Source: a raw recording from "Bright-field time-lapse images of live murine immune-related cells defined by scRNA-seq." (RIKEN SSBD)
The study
The depositors filmed single live mouse cells, then isolated each with an automated cell picker and profiled it by single-cell RNA sequencing, which gave its type. One set covers three cell lines (T cell, leukemia, hematopoietic progenitor), the other primary blood mononuclear cells.

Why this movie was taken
It is one of many single-cell recordings in a collection linking label-free images to sequencing-defined types, and was not chosen for any event. This cell was typed as the leukemia line; the file name suggests the three lines were imaged as a mixture. Greyscale transmitted light, Nikon Ti2-E inverted microscope, 20x objective, one focal plane, no reporter; brightness is optical contrast and depends on focus. 30 frames, 1 min apart, 0 to 29 min. The field is a 32 x 32 µm crop, enlarged 4x (0.08 µm per pixel as shown), with fixed contrast and no frames dropped or averaged. The crop appears re-centred on the cell in each frame (inferred), so travel cannot be read and neighbours or debris may shift. Any other cell is of unknown type. No treatment or stimulus is recorded; medium, temperature and substrate are unknown.

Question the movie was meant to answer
What do the shape, outline and visible internal texture of this cell look like over 29 min, and do they change?

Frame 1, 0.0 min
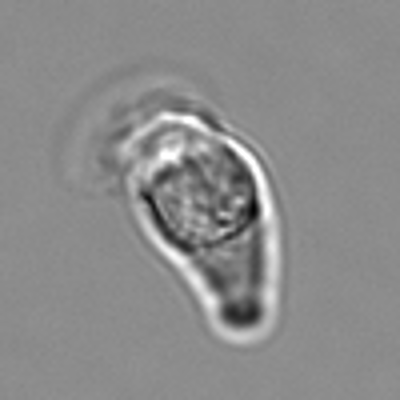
This is a single mouse cell, typed afterwards by its RNA as the leukemia line and filmed without label, so contrast comes from refractive differences between cytoplasm, nucleus, organelles and medium. Blood-lineage cells are typically round in suspension but can polarise. In other leukocytes, actin polymerisation pushes out a thin front while myosin II contracts the cortex at the rear and gathers it into a tail, the uropod. The recording probes no stimulus; it asks how stable this cell's form and texture are over half an hour.

At the start the cell is already polarised, about 20 µm long and 11 µm at its widest. A broad body holds a mottled, rounded compartment about 9 µm across with a sharp lower border, probably the nucleus, which would fill most of the body as is common in blast-like cells. Beyond it the cytoplasm narrows to a smooth, blunt, nearly organelle-free tail that resembles a uropod. At the opposite end a faint, ruffled fan extends past the body, probably a thin lamellipodium or veil, partly out of focus. This front-to-rear layout suggests a motile cell, but one frame cannot show movement, and re-centring hides travel. The intact outline and absence of blebs give no sign of death.

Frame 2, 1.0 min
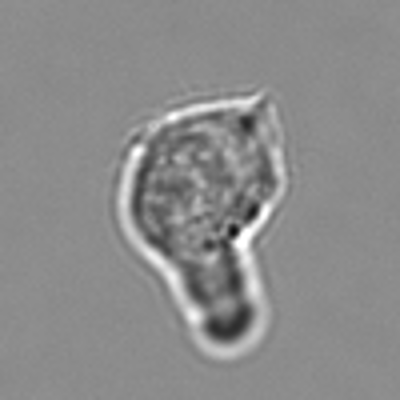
The cell is remodelling its front and neck within a minute while keeping its tail, so its polarity persists although its outline does not. The broad faint fan is no longer visible; the front is now a taut, smooth arc ending in a pointed corner with a thin pale flap beside it. Probably the actin veil was withdrawn or folded and protrusion shifted sideways, though rolling or a focus change could also hide a thin sheet.

Behind it the body has broadened to about 13 µm, and the even taper has become a step: one flank indents sharply where body meets tail, leaving a neck about 6 µm wide. Local myosin II contraction of the cortex could produce this, pushing cytoplasm forward. Small dense granules, perhaps vesicles or lipid droplets, sit by the indentation, while the tail stays nearly organelle-free. The compartment's crisp rear border has blurred and mottling now fills the body, so my earlier nuclear outline is less certain.

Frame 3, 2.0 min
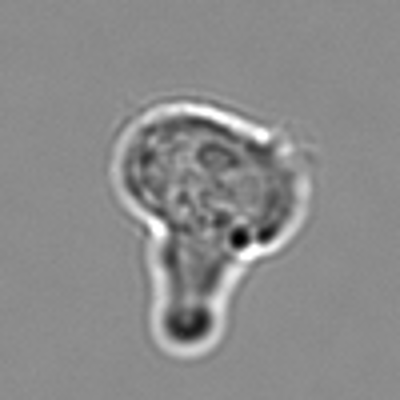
The cell is drawing a clearer boundary between body and tail: the flank that tapered smoothly a minute ago now has its own notch, so the tail is set off on both sides. The notches are offset along the axis, so this is not an even ring like a cytokinetic furrow. Uneven cortical contraction by myosin II could produce it, though the body bulging sideways over a stable tail would look similar.

The body has widened across the axis to roughly 15–16 µm while overall length stays near 20 µm, suggesting cytoplasm shifted sideways rather than the cell rounding up. The pointed front corner has gone, leaving a small, faint protrusion on that shoulder, consistent with continued membrane remodelling there. Two dense granules remain near the granule-bearing flank's junction with the tail; one looks larger and darker, perhaps from refocusing or rotation. The tail persists as a rounded knob. Oval outlines now appear inside the body, but they do not settle where the nucleus lies.

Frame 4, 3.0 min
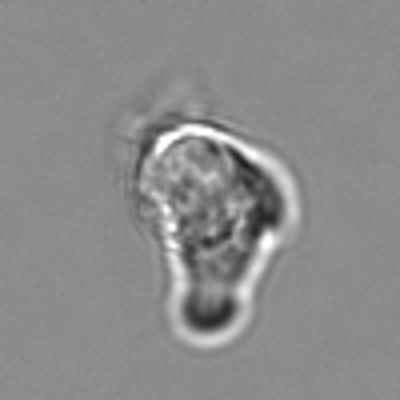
The cell has made or re-exposed a thin front veil while its body narrows and draws closer to its tail. A faint, ruffled sheet now extends about 4 µm beyond the front and wraps the flank opposite the previous minute's small flap. This is probably actin-driven lamellipodium, so the protruding side appears to switch within minutes, although a focus change or rolling could also reveal a sheet already there.

The body has shrunk from roughly 15–16 to 12–13 µm across, and the cell without its veil from about 20 to 18 µm long. Since both fell, the cell may have thickened out of plane or put cytoplasm into the veil. The notch beneath the veil has opened into a straight flank, so the two-sided boundary was transient. Mottled cytoplasm now fills the former neck, leaving only a short clear knob, as expected if the rear is contracting forward or contents are flowing back. The two dense granules are no longer distinct, probably displaced or out of focus.

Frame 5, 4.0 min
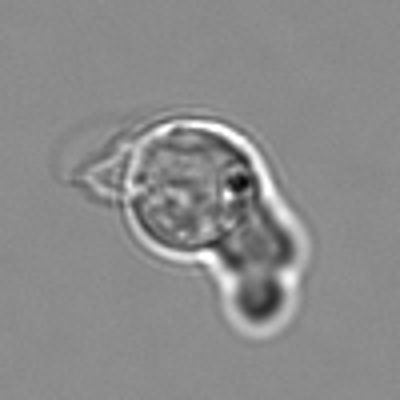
The cell is rounding its body while setting a long tail apart again, so last minute's drawing-in of the rear did not continue. The body is now almost circular, about 11 µm across. The mottled contents that filled the neck are largely confined to it, behind a curved rear border like the one at the start. That border could be the edge of the nucleus or of packed organelles. Higher cortical tension around the body could round it and squeeze clear cytoplasm into the tail, though rotation may contribute.

The tail has two smooth lobes separated by a waist, which suggests uneven cortical contraction rather than division. It also lies off the body's axis, so the cell has bent or turned.

The front veil has narrowed to a sharp-edged, pointed flap about 4–5 µm long, with a faint sheet beside it; probably a lamellipodium folding or partly withdrawing. A dense granule beside a bright spot is distinct again near the tail-side flank, consistent with refocusing or displacement.

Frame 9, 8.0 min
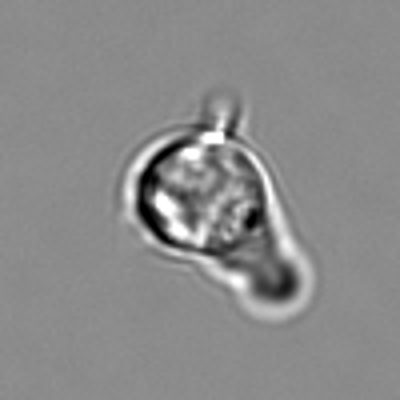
The cell spreads its front and then abruptly compacts, keeping its tail throughout. By 5–6 min the pointed flap has given way to a broad ruffled edge, the cell is about 21 µm long, and mottled contents extend into the neck. At 7 min the body rounds and the neck is set off again. Within the next minute the body shrinks from about 13 to 11 µm across, the ruffled edge disappears and a blurred stub about 3 µm long stands on one shoulder. Cortical contraction with lamellipodial withdrawal is a likely cause, the stub being a folded remnant or a small bleb.

The body also gains a dark rim and strong bright patches while the tail looks much as before, so it has probably thickened or tilted out of focus rather than changed composition.

The dense granules stay at the rear of the body, near the tail, suggesting a lasting front-to-rear arrangement of organelles. The tail's two-lobed waist was transient, gone by 5 min, further evidence against division.

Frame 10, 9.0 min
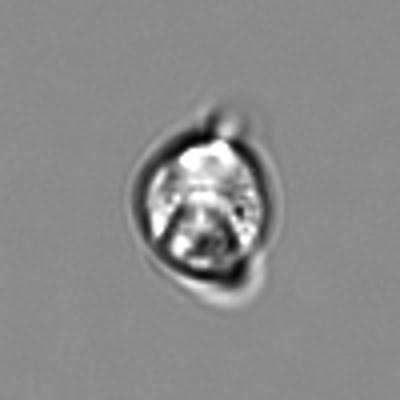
The cell loses most of its projecting tail within a minute, the first real break in the tail's persistence. The clear knob is now a blunt corner only about 2 µm long, and the cell, without its front stub, has shortened from about 17 to 13 µm while the body stays near 11 µm wide. Because the body did not widen, the tail's contents have probably moved out of plane. The rear may have contracted into a thicker cell, or the tail may have swung above or below the body.

An arch-shaped border about 6 µm across now stands in the body's rear half, where a folded tail could show through, though the nucleus or a membrane fold could also produce it. The dark rim now almost encircles the cell, consistent with rounding up, with some defocus possible. The dense granule keeps its flank, which argues against a large roll. The front stub shortens to about 2 µm, so both ends are drawing in. The intact outline and absence of widespread blebbing give no clear sign of death.

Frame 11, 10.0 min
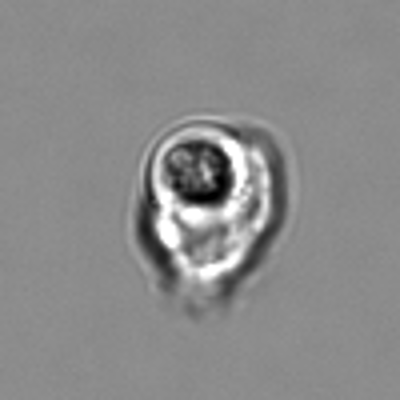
The cell has probably tipped so that its tail now points along the optical axis and is seen end-on. A sharply bounded dark disc about 5.5 µm across, ringed by a bright band, lies over the end that carried the front stub. Its size is close to that of the arch a minute ago and of the earlier neck and tail, which favours a folded or swung tail over one simply absorbed by contraction. An out-of-focus lobe can refract light this way, so the darkness need not mean denser contents. A large vacuole, the nucleus or an overlying cell remains possible.

The front stub has gone, while faint projections about 2–3 µm long appear at the opposite end. They could be new membrane protrusions or the old front turned round, so front and rear can no longer be assigned confidently. The single dense granule is no longer distinct, weakening my earlier argument against a large roll. The outline remains intact, about 12 µm wide.

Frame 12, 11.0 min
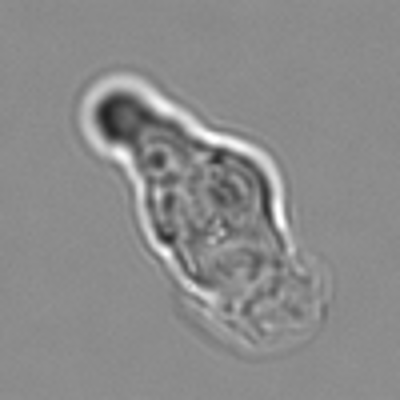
The cell is stretched out again with a clear polarity, and its axis has reversed: a smooth, nearly organelle-free knob about 4 µm wide now points almost exactly opposite to the tail's direction at 8 min, and a broad ruffled sheet extends about 4–5 µm beyond the body at the other end. Overall length, counting the projections, has grown from about 16 to 25 µm within a minute, while the body is about 11 µm wide. The knob emerges from the end where the dark disc lay, and the sheet lies toward the end that had the faint projections. The tail swinging end-on and over to the far side of the body explains this more easily than rebuilding both ends, though rapid relaxation and new actin-driven protrusion may contribute. No second cell is in view, so an overlying cell is a less likely source of the disc.

The rounding suggested at 9 min therefore now looks more like tilt than true rounding up. A dense granule again sits near the tail base, suggesting the front-to-rear organelle arrangement persisted. The sheet, probably a lamellipodium, contains folds and dark streaks, so it may be thicker than a plain veil. Several rounded outlines still leave the nucleus unidentified.

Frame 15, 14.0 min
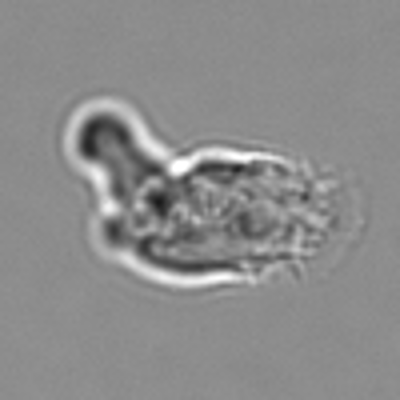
The cell probably steers by splitting its front and keeping one branch. At 12 min it is compact, with a single ruffled sheet opposite the tail. By 13 min that front has become two protrusions about 4–5 µm long, separated by a taut, smooth edge, making the body triangular. A minute later only one side still carries a broad front, and the body has swung into line with it, at an angle to the tail. In neutrophil-like cells whose front is split by an obstacle, the two actin-rich fronts stretch the cell until one stalls and retracts, and myosin gathers at the loser only after the choice (PMC10150694). The taut edge fits that kind of stretching, though no obstacle is seen here and neither protein is reported. The small rounded lobe beside the tail base may be the loser's remnant or a bleb.

The surviving front bears fine spikes and folds, with a faint sheet beyond them, probably lamellipodium with ruffles or short filopodia. The clear tail stays out throughout, and dense granules again lie near its base, supporting a stable uropod-like rear while the front is renegotiated. A small oval outline recurs in the front half, perhaps a vacuole or part of the nucleus.

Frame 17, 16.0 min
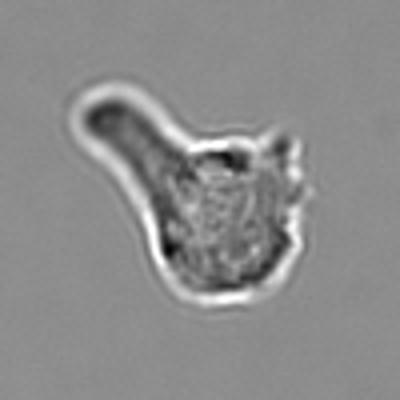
The cell withdraws or folds its broad front while its tail stays extended, so the branch that seemed to win the steering contest did not last. By 15 min the spiky front has narrowed to a pointed, curved flap with a long dark crease and a faint rim beyond it, probably a lamellipodium folding on itself. A minute later the body ends in a blunt edge bearing knobs about 1–2 µm long, perhaps ruffle remnants. The body's bulk now bulges toward one flank, though some of the front may be out of plane.

The lobe beside the tail base is absorbed into the tail's flank by 15 min, and a waist sits closer to the tail tip. Probably the constriction shifted rearward, making the lobe part of the tail rather than a lost front or bleb, as I suggested. By 16 min the waist has relaxed into a smooth, straight tail about 5 µm wide. A dense granule keeps to that flank, but by 16 min an equally dark, larger patch lies under the opposite flank, just ahead of the tail base. Dense material is therefore on both sides of the body's rear, which fits lasting polarity only loosely, and the patch could also be a cortical fold.

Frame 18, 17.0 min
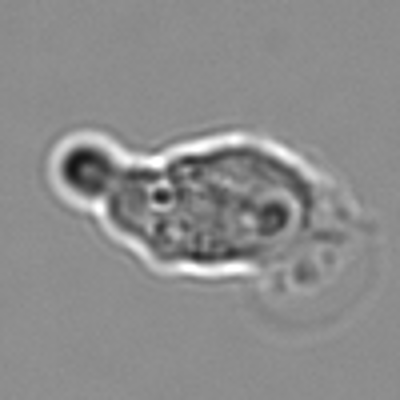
The cell re-extends a front in line with its tail, so the broad-front withdrawal at 15–16 min was a pause or a change of plane rather than loss of the leading edge. The lopsided body has become an elongated oval about 10 µm wide, and a faint, folded sheet reaches about 5 µm beyond it opposite the tail, probably a lamellipodium. A fainter arc outside it could be a very thin sheet or a diffraction ring from something out of focus.

The straight tail has become a dark round knob about 4 µm across, while its base has broadened into an organelle-poor shoulder. Cortical contraction at the tip could draw the base into the body, although the knob's darkness suggests tilt too.

One dense granule is now sharply focused just inside the shoulder, so rear clustering holds. The round, ringed structure about 2.5 µm across in the front half may be a vacuole, perhaps formed by ruffle closure, or an overlying out-of-focus protrusion.

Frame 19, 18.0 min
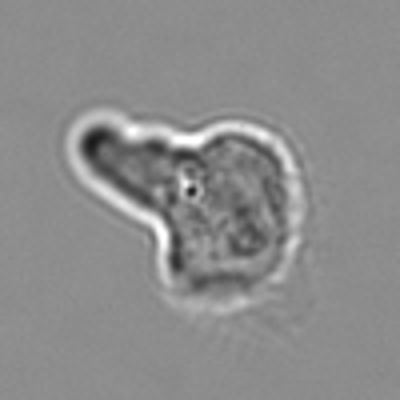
The cell shifts its rear constriction forward and bends, merging the knob and clear shoulder into one tapered tail about 7 µm long. The waist at the knob's base has opened, and both flanks now indent where the body begins, beside the dense granule. Probably cortical contraction relaxed near the tip and strengthened at the body junction. The knob's darkness has shrunk to a crescent at the tip, so some of this may be the tail levelling into the focal plane.

The body has broadened to about 14 µm across the new bend, while the folded front sheet has mostly gone. Only a soft margin and faint radiating lines about 2–3 µm long remain, perhaps a collapsed lamellipodium, short filopodia or retraction fibres, so the front's recovery was again brief.

The granule stays at the tail base despite the bend, supporting stable rear organisation. The ringed structure also persists in the front half, though fainter; outlasting the sheet makes an internal vacuole somewhat more likely than an overlying protrusion.

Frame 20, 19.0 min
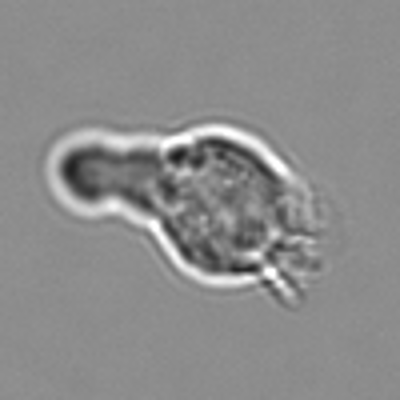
The cell straightens and rebuilds a front opposite its tail, continuing the cycle of brief fronts on a lasting axis. The bend has opened, the body has narrowed from about 14 to 11 µm, and the whole cell now spans about 22 µm. Finger-like projections and folds reach about 3–4 µm beyond the body, on the side where faint lines radiated a minute ago. Probably actin is pushing membrane out again there. The thickest finger, about 1 µm wide, looks more like a lamellipodial fold seen edge-on than a single filopodium, although refocusing could have sharpened existing structures.

The tail keeps its length but becomes a more even cylinder about 4 µm wide, with only a shallow waist near its tip, so its contraction pattern is still shifting. The sharply focused granule is gone; dark patches along one flank of the tail base may be it, displaced or defocused. The ringed structure is no longer distinct, which weakens the case for a stable vacuole.

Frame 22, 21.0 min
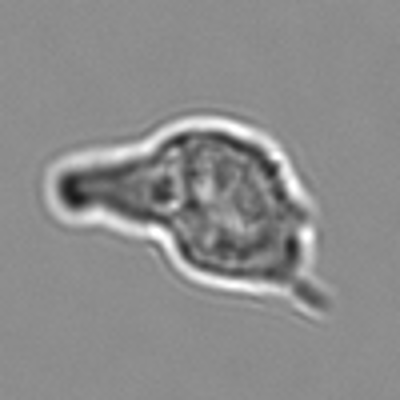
The cell spreads a broad front and pulls most of it back within two minutes, while its rear stays in place. At 20 min the fingers have given way to a knobbly, ruffled edge reaching about 5 µm beyond the body and wrapping one flank, probably a thick lamellipodium. By 21 min the front is taut and blunt, with only a stub about 3 µm long at one corner. The stub lies near the thick finger seen at 19 min, so it may be a lasting fold or a remnant left by cortical contraction.

The tail first forms a dark knob with a waist, then a cone with a tip about 3 µm wide, suggesting its clear contents shifted toward the body, though tilt could contribute. A ringed dense granule stays in the tail base, making the dark patches at 19 min likelier to be displaced granules. At 20 min a smooth oval fills most of the body, perhaps the nucleus, but its border becomes indistinct again.

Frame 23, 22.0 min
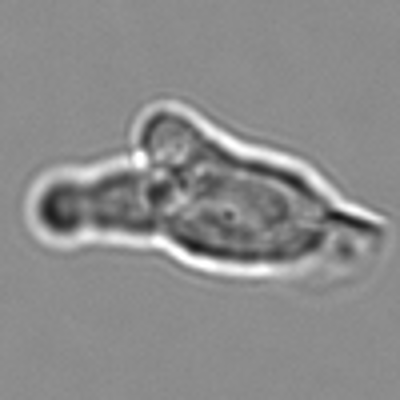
The cell stretches along its axis, rebuilds a front and bulges sideways at the rear, so the withdrawal at 21 min was again brief. The body narrows from about 12 to 8 µm, apart from a new rounded lobe about 4–5 µm wide beside the tail base. Cortical contraction probably squeezed cytoplasm both forward and into a weaker patch of cortex. The lobe contains mottled material and meets the tail at a sharp cleft, so a shoulder of the body left behind, or rotated into view, fits as well as a bleb.

At the opposite end a faint sheet reaches about 5 µm beyond the body, its straight dark edge probably a folded lamellipodium. The tail has regained its knob and waist, so the cone at 21 min was transient; contents may have flowed back, or the tail tilted.

Dense granules stay clustered at the tail base, again supporting lasting polarity. A smooth oval with a small dark dot in the narrowed body may be the nucleus with a nucleolus, though a vesicle could look similar.

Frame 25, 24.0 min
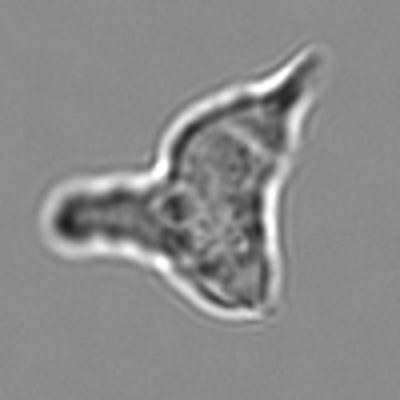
The cell rounds up, then spreads its front sideways into two corners, probably another competition between leading edges like the one at 13 min. By 23 min the lobe beside the tail base has merged into a body about 11 µm across, so it was a transient bulge, while a thick dark fold and a very faint veil remain in front. A minute later the veil is no longer visible and the body is triangular: one corner is drawn into a pointed horn about 5 µm long, the other is blunt, and a taut, slightly concave edge joins them. Actin pushing or adhesion at the corners, with cortical tension between them, would give this shape, though a refocused fold could contribute.

The tail stays out throughout, its knob and waist smoothing into a cylinder about 4–5 µm wide. A ringed dense granule remains at its base, so rear organisation again outlasts the front. The oval and dot of 22 min are not recognisable; a bright line near the horn could be a membrane fold or nuclear border, so the nucleus stays unidentified.

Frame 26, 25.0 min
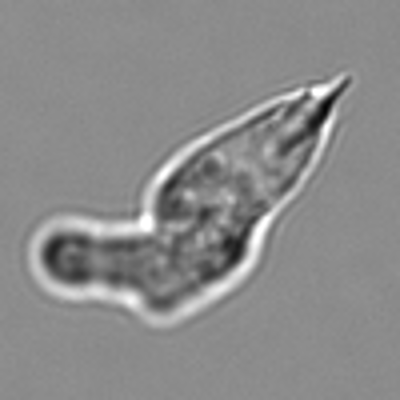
The cell resolves its two-cornered front within a minute, keeping the horn and withdrawing the blunt corner, so the body turns toward the winner. The triangle has become a spindle about 8–9 µm wide, pointing roughly 45° away from the tail, and the cell now spans about 29 µm. Cortical contraction on the losing side probably pushed cytoplasm toward the horn, although partial rotation could also narrow the body. A rounded shoulder beside the tail base may be what remains of the lost corner.

The horn ends in a needle-like tip, and dark creases run back from it into the body, which fits a lamellipodium folded or bundled along the new axis better than a lone filopodium.

The tail stays out, again with a knob and shallow waist, while a sharp cleft marks the inside of the bend. The ringed granule is no longer distinct at its base; smaller dark spots lie farther forward in the body, so it may have moved or defocused, weakening the evidence for fixed rear clustering.

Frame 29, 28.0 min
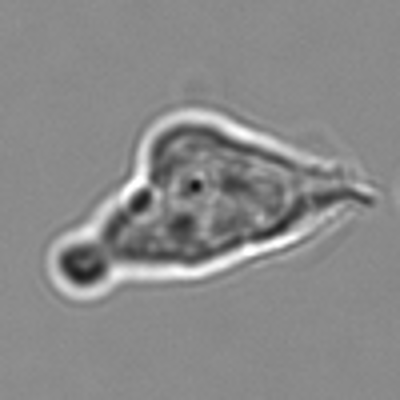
The cell abandons the horn that seemed to win at 25 min and builds a new front nearer its tail's axis, so that steering choice was temporary. At 26 min the body rounds behind a sharp border while the horn, still about 7 µm long and creased, points steeply away from the tail. By 27 min the horn is gone and only short ruffles about 1 µm long fringe the round body. A minute later the body tapers to a new bent tip with faint sheets beside it, probably a folding lamellipodium. Cortical tension likely rounded the cell before actin pushed elsewhere, though rotation could contribute.

The tail's two lobes become a taper, then mottled cytoplasm fills its base, leaving a clear knob about 4 µm wide. Probably the constriction moved toward the tip and contents flowed back. A dense oval at the body–tail notch could be a granule or a cortical fold, so it only tentatively restores rear clustering. A dark dot deeper in the body, ringed at 27 min, may be another granule or a nucleolus.

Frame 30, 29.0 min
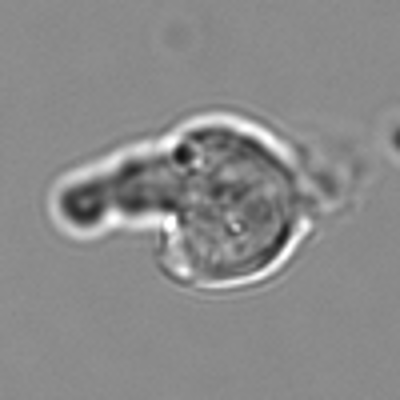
The cell rounds its body, withdraws the tapered front and sets a long tail apart again, repeating the cycle seen throughout. The body is now about 10 by 12 µm, and the bent tip has given way to faint, ragged folds reaching about 4–5 µm beyond it, probably a collapsing or refolding lamellipodium. The short knob is now the end of a tail about 9 µm long, with a waist near its tip and a sharp step at the body. Cortical contraction at that junction probably drove mottled contents forward, though rotation could also expose the tail. A thin, pale pocket on the stepped flank may be a membrane veil or shallow bleb.

The dense oval is now a round, ringed body at the tail base, making a granule likelier than a fold and strengthening rear clustering. The deeper dark dot is gone from its place; a small bright-centred dot on the body's other side could be the same structure displaced and refocused, or another granule, so the nucleus remains unidentified.

Over 29 minutes, outline and texture change minute by minute, while a tail is visible except around 9–10 min and polarity recurs. The cell shows neither division nor clear death.

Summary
This unlabelled leukemia-line cell holds a front-to-rear polarity while constantly remodelling its outline. A mottled body usually lies between an unstable, ruffled front and a smooth, organelle-poor tail resembling a uropod. In other leukocytes, actin pushes out the front and myosin II contracts the rear; here both are inferred from shape.

At 0 min the cell is tapered with a faint front veil. Over 1–8 min the body broadens, rounds and repeatedly sets off its tail. At 9–10 min the tail seems to vanish and a dark disc appears, probably the tail tipped end-on. At 11 min the cell is elongated again, with its tail on the former front side. Fronts then form and fail within minutes: they split into two corners at 13 and 24 min, resolve to one at 14 and 25 min, and that one is lost by 16 and 27 min. The tail's waist and knob shift too, but the tail stays out. At 29 min the body is round with ragged front folds.

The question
Partly answered. Shape and outline change clearly every minute: tapered with a veil (0 min), compact with a stub (8 min), straight-tailed with a blunt knobbly front (16 min), cone-tailed (21 min), and round-bodied with a waisted tail (29 min). The outline stays intact, with no division or clear death. The projected outline is on average about 15% larger from 11 min on than at 0–7 min, which could be spreading or simply a different side facing the lens. Visible texture also changes: mottling, oval outlines and dense granules come and go. One focal plane cannot separate true reorganisation from tilt or defocus, especially at 8–11 min, and the nucleus is never identified securely. Re-centring hides travel. A faint out-of-focus speck slips tailward past the cell by about 6–7 µm per minute at 26–28 min, as forward crawling would produce, but then changes course and may itself be drifting, so migration is not established. In three other recordings of the same line the cells ruffle and change shape too, but none keeps a comparable long tail, so this form may not be typical of the line.

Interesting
1. The axis reverses: by 11 min the tail points almost exactly opposite to its 8 min direction, with the switch at 9–11 min. The cell may have tumbled, or rebuilt its rear at the old front. Tumbling seems likelier (moderate confidence), because the dark disc and a granule near the new tail's base fit it, and no second cell is in view just before or after. Three-dimensional imaging with a uropod marker would distinguish them.

2. Fronts are short-lived while the tail persists, suggesting a stable rear with weak front commitment, perhaps from poor adhesion or no guiding cue. Some human chronic lymphocytic leukemia cells also polarise without an added stimulus (PMC7010256). Confidence is high for the shapes and low for the cause. Actin and myosin reporters, adhesive coatings, a chemokine gradient, and Arp2/3 or ROCK inhibition would test it.

3. Dense, sometimes ringed granules recur near the tail base (8, 21 and 29 min). They may be lysosomes, lipid droplets or vesicles held near the rear; in migrating T cells, endo-lysosomes gather at the uropod and promote myosin IIA activity there (PMC13503823). Recurrence is moderately certain; identity, and whether they are the same granules, is uncertain. Organelle dyes tracked in three dimensions, with microtubule disruption, would test it.

